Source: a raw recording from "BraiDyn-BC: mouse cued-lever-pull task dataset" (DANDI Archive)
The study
25 water-restricted, head-fixed mice were imaged over 15 sessions while learning to pull a lever with the right forelimb within 1 s of a tone and hold it for a water drop. This is one recording of many, not chosen for what it shows.

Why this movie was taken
It samples training day 14 in an awake female (VGluT1-Cre::Ai162, 174 days old). GCaMP6s in excitatory neurons reports population calcium, not single cells, through the intact skull. Olfactory bulbs are at top, visual cortex at bottom, left hemisphere on the left. Left panel: blue-excited fluorescence, fixed contrast. Right panel: blue minus violet dF/F, against each pixel's 25th percentile in the clip, -5.2% (black) to +37.2% (white); some blood-flow signal may remain on vessels. Excerpt of 59.4 s, 199 frames, about 0.3 s each (9 raw frames averaged), so faster changes are blurred. Spatial scale not recorded. Tones (0.2 s) at 3.8 and 12.1 s; water at 4.3 and 12.3 s. Longer pulls: 4.2-4.7, 5.1-7.4, 12.2-16.5 s; many brief untoned pulls from 20 to 57 s. Main licking: 4.2-10.1, 12.2-18.0, 20.0-21.7 s, then brief contacts around most pulls.

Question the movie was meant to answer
How does activity across the dorsal cortex relate in time and place to the tone, lever pulls, licking, reward and body movement?

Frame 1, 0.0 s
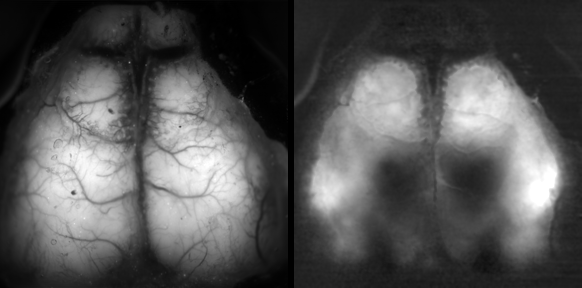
This is the dorsal cortex of an awake mouse, where GCaMP6s in excitatory neurons reports the pooled calcium of many cell bodies, dendrites and axons beneath each pixel. Frontal motor areas lie behind the olfactory bulbs, somatosensory areas behind and lateral to them, retrosplenial cortex along the midline and visual cortex at the back. Surface vessels absorb light and stand out as dark branches in the raw fluorescence. Thalamic input, long-range corticocortical axons and callosal fibres link these areas, so a tone, a pull or a lick can engage several at once in both hemispheres. The clip tests which areas follow cue, forelimb movement, licking and reward.

The cortex is already strongly active, 3.8 s before the first tone, as the mouse makes a brief untoned pull (0.1-0.3 s) and touches the lick sensor at 0.2 s. Calcium is high in both frontal areas (about +26%) and along both lateral margins, peaking in posterolateral cortex, slightly more in the right hemisphere; probably this is lateral somatosensory cortex, near auditory areas. Medial parietal cortex, perhaps including trunk and hindlimb areas, stays near baseline. The near-symmetric pattern suits orofacial movement, whisking or arousal accompanying the right-forelimb pull. GCaMP6s decays slowly, so some signal may outlast activity from before the clip.

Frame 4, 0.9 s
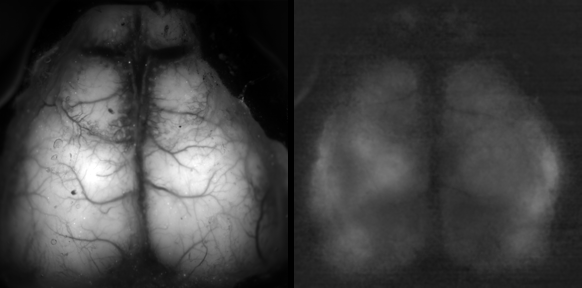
As the brief opening pull and lick end, frontal and lateral activity collapses within a second, while medial sensorimotor cortex becomes active, more strongly on the left. Calcium in both frontal areas falls slightly by 0.3 s, then steeply to about +6% by 0.9 s. The lateral margins also fade but remain above their surroundings. Such a fast, near-symmetric fall probably means that excitatory firing dropped sharply in these areas together and GCaMP6s is now releasing calcium, as expected when a brief movement or arousal bout ends.

The formerly quiet medial territory rises against this decline, so its neurons must be receiving new drive. The left patch climbs from about +2% to +14% by 0.6 s and outlasts the frontal signal, also brightening in raw fluorescence; its right counterpart rises less. Its location suggests limb or trunk somatosensory cortex. The rise begins with the right-forelimb pull at 0.1-0.3 s and is stronger in the opposite, left hemisphere, so sensory feedback from that limb and from postural adjustment is a plausible cause. No tone has sounded, so this shift is not cue-driven.

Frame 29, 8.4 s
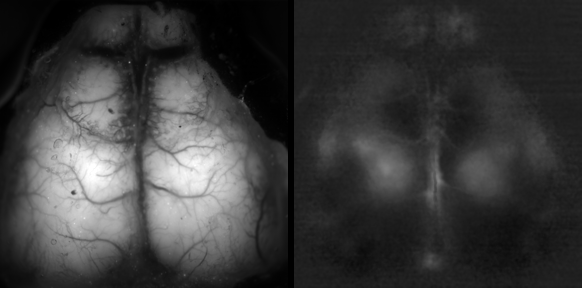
The cortex passes from quiet before the tone to broad task-related activation, which then narrows to a sustained somatosensory pattern. Calcium is low nearly everywhere at 2.1 s. By 3.0-3.3 s, before the tone, medial frontal and lateral somatosensory cortex rise slightly while limb somatosensory and visual areas stay low. Retrosplenial cortex climbs from then on, reaching about +10% at 3.9 s, after the tone but before the lever moves, and left visual cortex begins to rise. Because retrosplenial activity started before the tone, waiting or preparation explains it better than the cue alone.

Frontal and forelimb areas rise only at 4.2 s, as the pull and licking begin, and by 4.8 s frontal, sensorimotor and posterior visual areas are active in both hemispheres. Pull, water and licking overlap here and cannot be separated.

During the longer pull and licking, frontal and visual calcium falls, medial frontal cortex dropping lowest, but paired medial somatosensory patches persist, probably hindlimb or trunk with an extension toward forelimb. The load sensor also reads high body movement, so bracing or whole-body movement fits such symmetry better than the right forelimb alone. The patches weaken from 7.8 s, more on the right, as licking continues.

The sharp midline signal follows the sagittal sinus and its tributary veins, so it reflects blood volume or movement rather than neuronal calcium.

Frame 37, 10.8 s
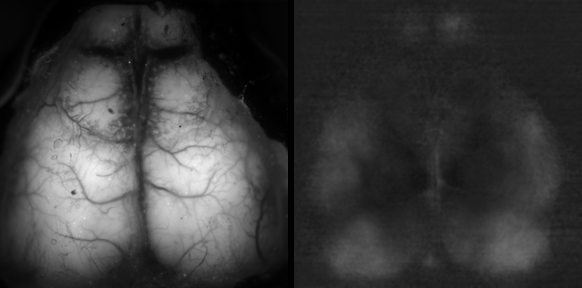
As licking ends, at about 10.1 s, the cortex leaves its sustained limb or trunk pattern and shifts activity laterally and posteriorly. The paired medial somatosensory patches hold until 8.7 s, fade by 9.3 s and are gone by 10.5 s, as expected if the postural drive or sensory feedback supporting them stops. Left lateral somatosensory cortex, probably whisker and face territory, becomes active by 9.6-9.9 s while licking continues; its right counterpart brightens by 10.5 s. Whisker or facial movement could explain this.

Visual cortex, low through 9.9 s, is active in both hemispheres by 10.5 s and stays so as lateral activity begins to fade. With no visual stimulus listed and the next tone still over a second away, eye movement, arousal or release from suppression during licking are all possible. Frontal cortex returns toward baseline.

The midline signal rises and falls within 0.3 s until licking stops, so brain or vessel movement probably contributes, not only the blood-volume change I suggested earlier.

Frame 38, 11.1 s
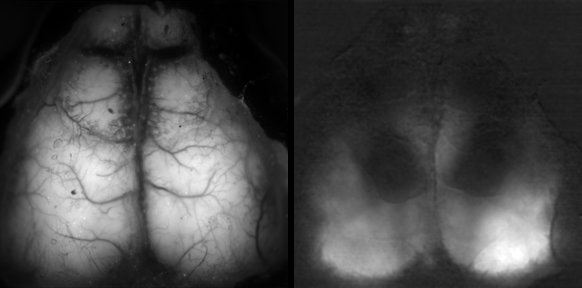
Excitatory neurons in posterior cortex fire in a strong, synchronous burst, turning the modest visual activity of 10.8 s into the dominant event within one 0.3 s step. Calcium surges in both visual cortices, peaking in the right, and rises in adjoining posterolateral and retrosplenial cortex. The paired limb or trunk somatosensory territories stay near baseline, as does frontal cortex, and the anterior part of lateral somatosensory cortex fades, so this is not a brain-wide arousal response. The quiet somatosensory patches have sharp medial and posterior borders, partly along veins, and the signal outside the brain does not rise, arguing against a general illumination change.

The tone is still 1 s away and licking stopped about 1 s ago, so neither cue nor tongue movement explains the burst. In other mouse studies, visual and retrosplenial areas often co-activate spontaneously through their reciprocal connections; that, a blink or eye movement, or an unlisted visual input are all plausible. Such abruptness fits simple release from licking-related suppression less well.

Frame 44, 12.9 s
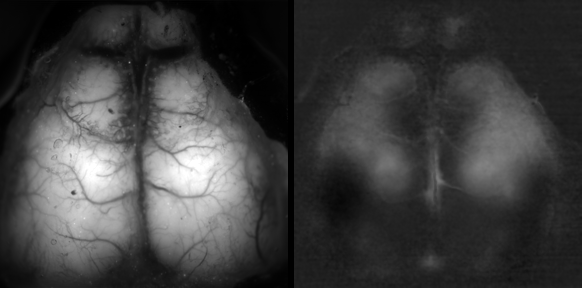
The posterior burst ends before the cue, and the cortex then switches to a bilateral sensorimotor state around the second tone and pull. Visual calcium holds at 11.4 s, falls steeply by 11.7 s and is nearly gone at 12.0 s, supporting a self-limited spontaneous or unlisted event. As it fades, a medial strip from retrosplenial toward secondary motor cortex stays active, while paired limb somatosensory cortex sinks to its lowest level, probably through reduced excitatory firing during a still, waiting posture.

By 12.3 s that trough has filled, and by 12.6 s frontal, lateral sensorimotor and medial somatosensory areas rise together, strengthening at 12.9 s. Tone, pull, water and licking overlap again, but the broader right-hemisphere response argues against right-forelimb drive alone; orofacial and postural movement probably contribute. Medial frontal, visual and left posterolateral (possibly whisker) cortex stay low. Visual activation, seen on the first trial, is therefore not obligatory. The midline vessel signal returns strongly at 12.9 s, during licking, consistent with brain movement.

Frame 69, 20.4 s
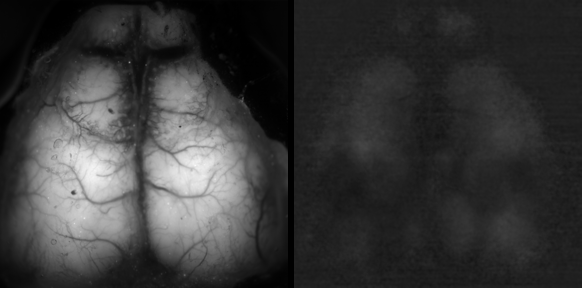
The cortex repeats the first trial's sequence: a bilateral somatosensory state during pulling and licking, then a switch to a different pattern once the mouth stops. Frontal calcium falls by 14.1 s. The paired limb or trunk patches sag to about +5% by 15.9 s while the lever is still held and licking goes on, then rebound to about +8-10% at 16.5-16.8 s as the lever is let go, and weaken by 18.0 s as licking ends. Steady holding therefore does not sustain them; limb or postural movement at release could explain the rebound. The olfactory bulbs do the reverse, brightest near 16 s, possibly reflecting sniffing while the mouse drinks.

By 19.2 s, between licking bouts and with little body movement on the load sensor, the limb patches are low, more deeply on the left, while medial frontal, lateral somatosensory (probably whisker or face), visual and right retrosplenial areas are active. Like the burst at 11.1 s this follows licking by about a second, but it also precedes the self-initiated pull at 20.0 s, and medial frontal, lateral and retrosplenial cortex were active before the first trial too. Preparation or whisking is therefore as plausible as post-consummatory quiet.

By 20.4 s, with licking and a pull under way, this pattern has collapsed and the troughs have filled, but only weak frontal and lateral activity appears. The midline vessel signal is absent too, so licking alone does not produce it.

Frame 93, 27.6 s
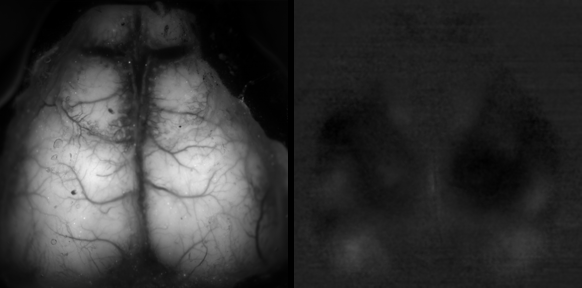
The cortex can enter its bilateral sensorimotor state without tone or water: by 21.6 s, late in licking and during a brief untoned pull, frontal, lateral and paired limb or trunk somatosensory areas are active, right forelimb cortex most (about +25%), while medial frontal cortex stays low. The load sensor reads some of its highest values here, so self-initiated movement and its sensory feedback probably drive it. The midline vessel signal, absent earlier in this bout, returns too, favouring body movement over licking itself.

After licking, medial somatosensory patches outlast frontal activity at 22.8 s, yet visual cortex is already active, so the two states can overlap rather than strictly alternate. By 24.0 s mainly focal visual activity remains, stronger on the right. At 24.3 s lateral somatosensory, medial frontal and retrosplenial cortex rise just before the pull and lick of 24.7-25.0 s, then a weaker frontal-lateral activation follows at 25.2 s. It narrows at 26.4 s to somatosensory cortex, stronger on the right, which again argues against right-forelimb feedback alone. By 27.6 s somatosensory cortex is a trough, deepest on the right, with modest visual activity.

The olfactory bulbs stay bright from about 21 s through the end of licking and brighten again by 25.5-26.4 s, possibly reflecting sniffing.

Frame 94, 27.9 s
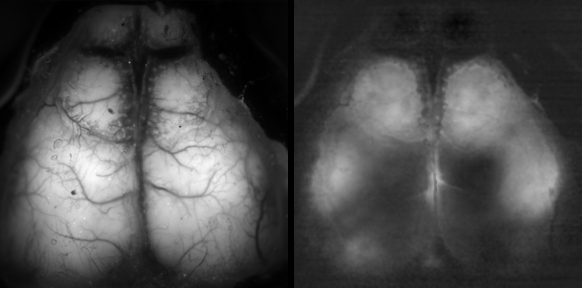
Excitatory neurons in frontal motor and lateral somatosensory (probably whisker and face) cortex fire together in both hemispheres, ending the quiet state within one 0.3 s step. Frontal calcium jumps from near baseline to a broad, near-symmetric plateau (about +18%), and raw fluorescence brightens there too. No tone or water occurs; the mouse makes an untoned pull and licks at 28.1 s, within this same step, so the activation is self-initiated and its symmetry suggests orofacial or whisker movement as well as the right forelimb. Frame averaging hides whether cortex or lever moved first.

The paired limb or trunk territories rise only slightly, the right one staying lowest, so they lag or are spared when motor cortex activates. The pattern resembles the opening of the clip, which also held a brief pull and lick and where medial activity rose as frontal activity fell; later feedback or postural engagement could explain that order. Left visual cortex keeps modest activity.

The midline vessel signal returns in the same step, too abruptly for blood-volume change alone, and faint edges appear outside cortex, favouring movement.

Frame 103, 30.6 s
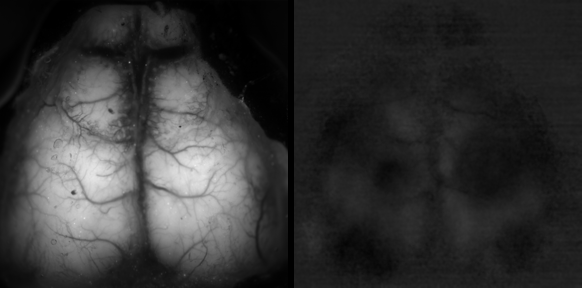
The sensorimotor activation that began with the untoned pull at 28.1 s sweeps backward and medially, then dies away within about two seconds. At 28.2 s activity spreads from frontal and lateral cortex into the quiet somatosensory troughs; by 28.5 s the paired limb or trunk territories peak as frontal calcium begins to wane. They were delayed by about 0.3-0.6 s, not spared. The order fits movement followed by sensory feedback or postural engagement, though a corticocortical spread is also possible.

Visual cortex, active on the left from the start, strengthens there by 28.5 s and joins on the right by 28.8 s, with a small right focus lasting to 29.4 s after frontal activity has collapsed. Left lateral somatosensory cortex (probably whisker) and paired medial frontal patches, stronger on the left, then rise again from 29.4 to 30.0 s, a weak new activation rather than a remnant. By 30.6 s somatosensory troughs have returned, visual cortex is low and the whole cortex is near baseline, so quiet need not bring visual activation.

The midline vessel signal fades by 28.8 s while cortex is still active, again favouring brief movement. The olfactory bulbs brighten once more as frontal activity wanes.

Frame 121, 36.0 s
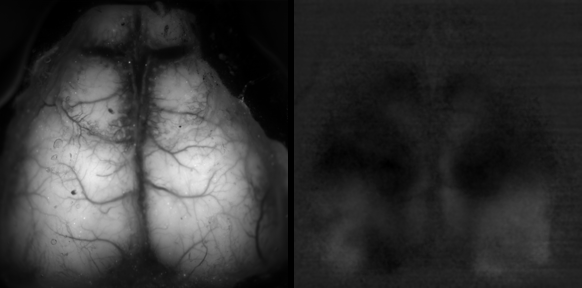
The cortex alternates rapidly between visual and sensorimotor states without tone or water. The pull and lick at 31.1 s bring only weak frontal-lateral activation, with focal left visual activity in the same step, so not every pull recruits sensorimotor cortex strongly. By 32.1 s visual cortex is strongly active on both sides, peaking on the right, and at 32.4 s limb and lateral somatosensory areas sink into the broadest paired troughs so far. Like the 11.1 s burst, this follows the last lick by about a second, though here the licking was a single brief contact; stillness after movement, eye movement or an arousal shift are all possible.

At 33.0-33.3 s medial frontal, lateral somatosensory and retrosplenial cortex surround the still-low limb territories, just as a pull begins at 33.3 s. The limb territories join by 33.6 s and the olfactory bulbs brighten by 34.2 s. That order again suits movement followed by feedback, and sniffing could drive the bulbs.

At 34.8-35.1 s visual cortex is lowest although somatosensory cortex is mostly quiet too, so the two are not simple opposites. Medial frontal, retrosplenial and left probable whisker cortex then become active again, peaking at 35.4 s without any listed pull. By 36.0 s modest visual activity returns, broader on the right, with limb troughs deepening again.

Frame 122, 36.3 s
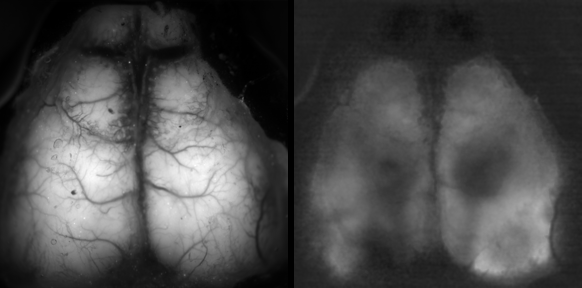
Excitatory neurons across most of dorsal cortex become active together within one 0.3 s step. Calcium rises in frontal, lateral somatosensory, retrosplenial and visual areas of both hemispheres, and raw fluorescence brightens too. No tone or water occurs, and the next pull and lick register only at 36.6 s, as this step ends. Widespread activity therefore leads the lever, as preparation, arousal or early body movement would; it is not feedback from the pull.

Unlike the 11.1 s burst, frontal cortex joins the visual activation, so the visual and sensorimotor states I described as alternating can also combine. Right visual cortex is strongest, with a brighter rim around a weaker centre, perhaps higher visual areas outpacing part of primary visual cortex, though movement could exaggerate the outermost edge. The right limb or trunk territory remains a clear trough and the left a shallower one, so their neurons lag or are spared.

The olfactory bulbs dip as cortex rises, which argues against a uniform illumination change. The midline vessel stays dark, unlike at 27.9 s, but sharp edges at the brain margin still suggest slight movement.

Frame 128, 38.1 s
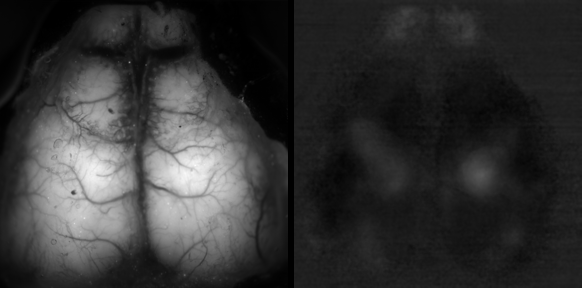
The dorsal cortex completes a sequence from widespread activation to focal somatosensory activity as the mouse pulls and licks at 36.6-37.0 s. Frontal and lateral sensorimotor areas peak at 36.6 s while visual calcium is already falling, so the combined state at 36.3 s was probably a brief handover between the two patterns. The limb or trunk territories were delayed, not spared: their troughs fill by 36.6 s and become distinct bilateral peaks by 36.9-37.2 s. Frontal activity then fades, nearly gone by 37.8 s, with the lateral margins following.

This repeats the order seen after 27.9 s, again around a pull, strengthening the case for movement followed by limb or trunk feedback, although corticocortical spread remains possible. The midline vessel signal and sharp edges at 36.6 s support brief movement. The right patch strengthens slightly at 38.1 s as the left weakens, suggesting continued input rather than only slow GCaMP6s decay; left-sided limb or postural feedback is plausible. The olfactory bulbs again brighten late, possibly with sniffing, while most other cortex falls below its baseline.

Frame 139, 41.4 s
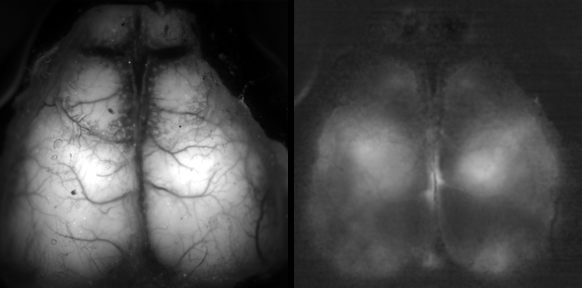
The cortex falls into deep quiet, then enters another bilateral sensorimotor state without tone or water, around untoned pulls and licks at 39.7 and 41.3 s. The limb or trunk patches fade by 38.7 s as small visual foci appear, and by 39.3 s lateral somatosensory cortex is a deep paired trough, probably from reduced firing during stillness. A faint right limb focus remains within it. The trough is filling by 39.6 s, with weak activity behind and lateral to it.

At 39.9 s frontal, lateral and limb territories rise together in one step, and by 40.2 s the right limb patch is sharply peaked. The limb delay seen after 27.9 and 36.3 s is therefore absent or shorter than 0.3 s, so it is not a fixed rule. Frontal calcium then wanes while both somatosensory patches persist and broaden anterolaterally by 41.4 s, suggesting continuing feedback from limbs, posture or face; the load sensor reads its highest value of the clip. Posterior visual cortex joins modestly, while the band between stays low.

The midline vessel signal peaks only at 41.4 s, with the second pull, so later movement explains it better than delayed blood-volume change.

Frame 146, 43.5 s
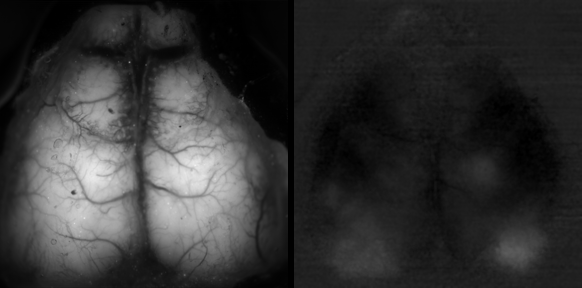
The bilateral somatosensory state peaks, then collapses into stillness-like quiet, leaving visual cortex as the main active area. Limb, trunk and lateral somatosensory calcium surges again after the brief pull and lick at 41.3-41.4 s, reaching about +20-28% by 41.7-42.0 s with only weak medial frontal foci, so sensory feedback or postural drive probably outweighs motor activation here. By 42.6 s all these areas are falling while the olfactory bulbs brighten, again late in the bout and possibly with sniffing.

The decline over about a second could be reduced firing plus GCaMP6s decay. Frontal and lateral areas sink below baseline by 43.2-43.5 s, while a right limb focus lingers, as it did around 39 s, suggesting that it is the last to lose input or had the most calcium to clear. Right visual cortex dims until 43.2 s, then brightens again at 43.5 s, slightly more laterally, which points to fresh drive rather than leftover calcium.

The midline vessel signal drops steeply by 41.7 s, while the somatosensory response is still growing, again favouring brief movement over delayed blood-volume change.

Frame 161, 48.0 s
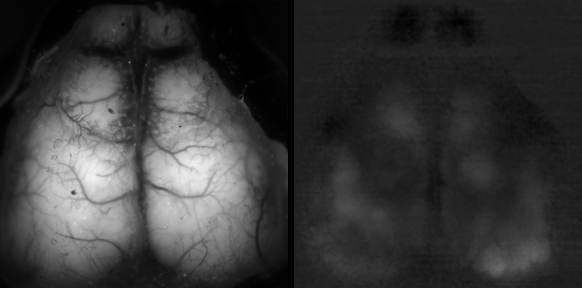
The cortex runs another sensorimotor sequence without tone or water, this time beginning asymmetrically and before the lever moves. Visual activity has faded by 44.4 s, when weak frontal activation accompanies a focus in right lateral somatosensory cortex, probably whisker or face territory. That focus reaches about +10% at 44.7 s and +15% at 45.0 s, well ahead of the left, while the pull and lick begin only at 45.0 s, so left-sided facial or whisker movement probably came first. Limb or trunk patches rise from 45.0 s and become distinct by 45.6 s, as activity spans both hemispheres, again fitting movement followed by feedback; edges outside cortex suggest movement then.

By 46.5 s frontal and lateral firing has dropped, leaving limb foci, mainly the right, and right visual cortex. The right limb focus outlasts the left through 47.4 s amid deep lateral troughs. This repeated asymmetry suggests stronger or longer drive there, though slow calcium clearance contributes.

At 48.0 s paired medial frontal patches, left posterolateral cortex and a broader right visual band are active as the next pull begins at 48.2 s, so this is probably preparation or the first sign of that movement. The olfactory bulbs dip before the bout, brighten during it and dip afterward, consistent with sniffing changes.

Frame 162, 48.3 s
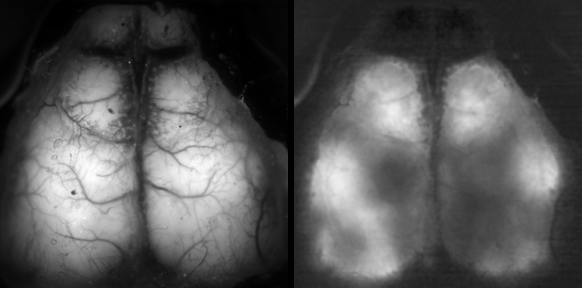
Excitatory neurons in frontal and lateral somatosensory cortex fire together on both sides within one 0.3 s step, without tone or water, during an untoned pull (48.2-48.7 s) and licking from 48.3 s. The strongest calcium, about +30%, is in left posteromedial frontal cortex and left posterolateral cortex, both faintly active at 48.0 s. The left bias suits the right-forelimb pull, but strong right frontal and lateral responses suggest that tongue, whisker, facial or postural movement also contributes.

The left lateral activity curves backward and medially around a weaker centre, probably recruiting higher visual or parietal areas more than primary visual cortex, as on the right at 36.3 s. Both limb or trunk territories lag, and the earlier right focus no longer stands out. The olfactory bulbs stay low, arguing against uniform illumination change, while sharper edges outside cortex suggest slight movement.

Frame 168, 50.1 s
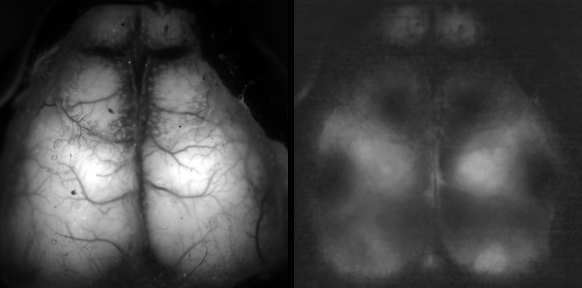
The sensorimotor activation passes from frontal and posterolateral cortex to limb somatosensory cortex, another delayed sequence around a pull. Frontal and lateral calcium is already falling at 48.6 s as a right limb or trunk focus appears. On the left, a more anterolateral focus emerges by 48.9 s, probably forelimb cortex, then extends medially. A left forelimb focus would suit feedback from the right-forelimb pull, while the right patch again suggests postural or opposite-limb input.

From 49.5 s, posterolateral (probably whisker) and medial frontal cortex become paired troughs while the limb patches persist and strengthen, the right most, to about +22% at 50.1 s. A second brief pull at 49.5 s and high body movement on the load sensor make renewed limb or postural input likely, not only slow GCaMP6s decay. Visual activity peaks on both sides around 48.6-48.9 s, then narrows to a right focus.

The olfactory bulbs brighten from 49.2 s, again late and possibly with sniffing. The midline vessel signal builds from 49.5 s, with that second pull, so movement explains it at least as well as delayed blood-volume change.

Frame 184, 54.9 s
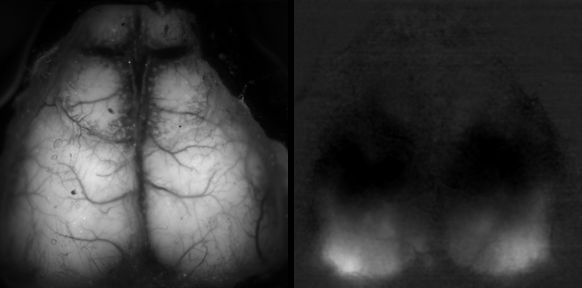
Excitatory neurons in visual cortex of both hemispheres build the strongest and longest posterior event in the clip, while sensorimotor activity fades, briefly returns and then collapses. Visual calcium rises by 51.0 s, first on the left, while the limb or trunk patches are still active, sharpens laterally by 51.6 s and exceeds the top of the +37% range on both sides around 52.2-53.7 s. The lateral peaks probably include lateral primary or higher visual areas. Lasting over three seconds, this suggests continuing drive rather than one burst; eye movement, arousal or an unlisted visual input remain possible. It began well before the pull of 52.6-53.0 s, so that pull did not cause it.

The limb patches fall near baseline by 52.5 s, then return to about +8% at 52.8 s and +13% by 53.4 s, after that pull and lick, with faint frontal activity as the olfactory bulbs brighten, so stillness is not required for visual activation. By 54.9 s limb and lateral somatosensory areas are deep paired troughs, probably through reduced firing, while weaker visual activity persists.

The midline vessel signal fades by 50.7 s and returns strongly at 52.5 s with the pull and before the limb response, making movement likelier than delayed blood-volume change.

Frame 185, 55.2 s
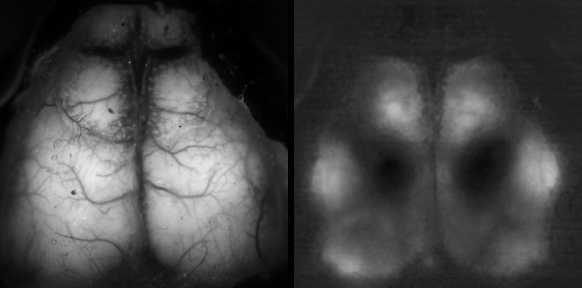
Excitatory neurons in frontal motor and lateral somatosensory (probably whisker and face) cortex switch on together in both hemispheres within one 0.3 s step, ending the visual-dominated state. No tone, water, pull or lick is recorded here: the last pull ended at 53.0 s, and the load sensor reads little body movement. This internally generated activation is therefore not lever pulling or licking; whisker or facial movement, which neither sensor would catch, or an arousal shift fits the paired lateral peaks. Frontal activity is more focal on the left and broader on the right.

The limb or trunk territories remain troughs, though narrower as their medial and lateral neighbours are recruited, again placing them last or sparing them, as at the onsets at 27.9 and 36.3 s. Visual calcium drops in the same step, more on the right, leaving a left lateral focus; firing there was probably already waning, with slow GCaMP6s decay accounting for some of what remains. Retrosplenial cortex rises modestly. The midline vessel stays dark, unlike at 27.9 s, which fits little body movement.

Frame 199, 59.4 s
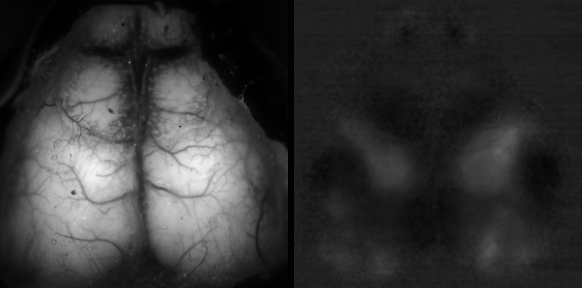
The cortex drops the 55.2 s activation within 0.6 s, then enters a separate sensorimotor bout around an untoned pull and licking at 56.3-57.1 s. At 55.8 s frontal and lateral calcium is nearly gone while the limb or trunk troughs persist, so limb recruitment does not follow this activation, which had no pull or lick; brief whisking without postural engagement is plausible.

By 56.7 s, during the pull, anterolateral sensorimotor and visual cortex are active on both sides and limb calcium is already rising. Limb patches become distinct by 57.3 s, then jump from about +12% to +19-22% at 57.9 s, 0.8 s after the lever is released, so this second surge needs another source, probably postural movement. Medial frontal and posterolateral (probably whisker) cortex, the earlier peaks, stay low. The two bouts therefore engage different networks, the second better suited to orofacial, forelimb or postural movement.

Frontal activity is gone by 58.8 s as the limb patches persist and the olfactory bulbs brighten, again late. By 59.4 s bulb and left visual activity has collapsed and limb activity is fading, the right side strongest, as before. The midline signal comes and goes twice, with the pull and again at the 57.9 s surge, favouring movement over slow blood-volume change.

